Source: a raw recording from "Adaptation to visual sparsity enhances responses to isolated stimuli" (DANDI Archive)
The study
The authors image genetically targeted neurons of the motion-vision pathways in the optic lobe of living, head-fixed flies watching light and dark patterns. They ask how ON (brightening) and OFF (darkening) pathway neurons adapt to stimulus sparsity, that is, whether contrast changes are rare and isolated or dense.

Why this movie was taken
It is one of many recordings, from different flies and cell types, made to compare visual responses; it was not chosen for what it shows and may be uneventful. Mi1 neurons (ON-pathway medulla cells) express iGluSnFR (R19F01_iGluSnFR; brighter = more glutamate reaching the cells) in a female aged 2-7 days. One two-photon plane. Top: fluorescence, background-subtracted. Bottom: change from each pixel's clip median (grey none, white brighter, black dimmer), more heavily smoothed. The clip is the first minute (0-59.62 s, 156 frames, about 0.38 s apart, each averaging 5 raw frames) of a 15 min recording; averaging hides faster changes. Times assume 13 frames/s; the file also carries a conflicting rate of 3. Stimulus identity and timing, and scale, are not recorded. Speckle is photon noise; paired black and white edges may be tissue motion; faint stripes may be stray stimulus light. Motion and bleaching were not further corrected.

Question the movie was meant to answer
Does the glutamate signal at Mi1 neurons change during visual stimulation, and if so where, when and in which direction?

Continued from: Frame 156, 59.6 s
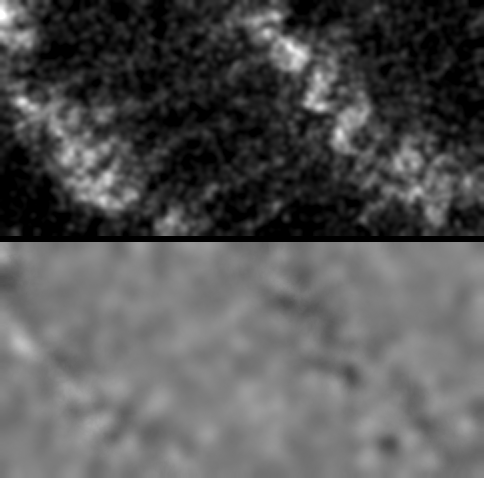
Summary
Mi1 neurons repeat in every medulla column and pass ON signals on to T4. From other work, L1 supplies them with glutamate, releases less after brightening, and acts on Mi1 partly through GluClα [PMC6845231]. Mi9, another glutamatergic cell, also falls silent in light [PMC8891015]. Here iGluSnFR marks two bands of Mi1 arbors, one clumped and one continuous.

Apart from a low in the very first frame, glutamate around the continuous band falls by about 30–35% in seven lows, starting near 4.2, 6.2, 8.1, 10.0–10.4, 12.3, 14.2 and 16.2 s. They come 2 s apart and last about a second. A rebound above baseline follows each, clearest at 7.3, 9.2, 13.5 and 17.3 s. The clumped band changes by only about 3%.

The rhythm stops after 17 s. Four brief lows follow near 28, 39, 48 and 56 s, and these travel along the band: from the corner end outward at 28.1–28.5 s and probably at 56.2–56.5 s, and the opposite way at 38.5–39.2 and 47.7–48.5 s. A rebound follows in at least part of the band each time. Signal is steady from 57.7 s to the end.

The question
Yes, very probably. Glutamate signal changes along the continuous band, mainly as decreases with brief rebounds. The low at 10.4 s shows this best, with the clumped band still bright; 17.3 s shows a rise in the same arbors, and 59.6 s the quiet state. Bleaching or uniform dimming would not spare one band or recover so fast.

The stimulus is not recorded, but grain from probable stray light marks the early lows, and it pulses at nearly the same times in four other Mi1 iGluSnFR flies. In three of those the late sweeps also recur at about the same times, mostly in the same order. Chance movement or focus shifts would not repeat across animals, though movement does shape some late frames. The direction fits less glutamate in light and more on return to darkness, but the polarity is inferred, not recorded. The early lows do not weaken on repetition, so the clip shows no adaptation.

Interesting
1. Only one band of Mi1 arbors loses glutamate signal clearly. In other work, Mi1's M1 and M5 dendrites lose signal in light, while M9–10 gives weak increases to both light and dark [PMC6845231], so the responding band resembles an L1-fed layer; Mi9 in an inner layer is an alternative. High confidence in the difference, low in the source. Identify the layers anatomically, then silence L1 or Mi9 separately while imaging both bands.

2. The late lows sweep along the band in about a second or less, in opposite directions on different occasions, with a rebound behind. Probably a moving edge or bar crosses the columns in turn. Good confidence in the sweeps at 28 and 39 s, less at 48 and 56 s. Align the recording to the stimulus log and map each column's receptive field.

3. Glutamate exceeds baseline after lows. Terminals may rebound after suppression, or darkening may drive more release than the intermediate background does. Good confidence in the rise, low in the mechanism. Record faster, with light and dark steps of varied duration from grey.

4. The thin branch reaching into the dim zone fades by a quarter to a half in each early low. Glutamate may reach Mi1 processes outside the dense layer, by local synapses or spillover. Moderate confidence, because it is faint. Image a volume with a motion reference, and map glutamatergic synapses onto such branches in a connectome.

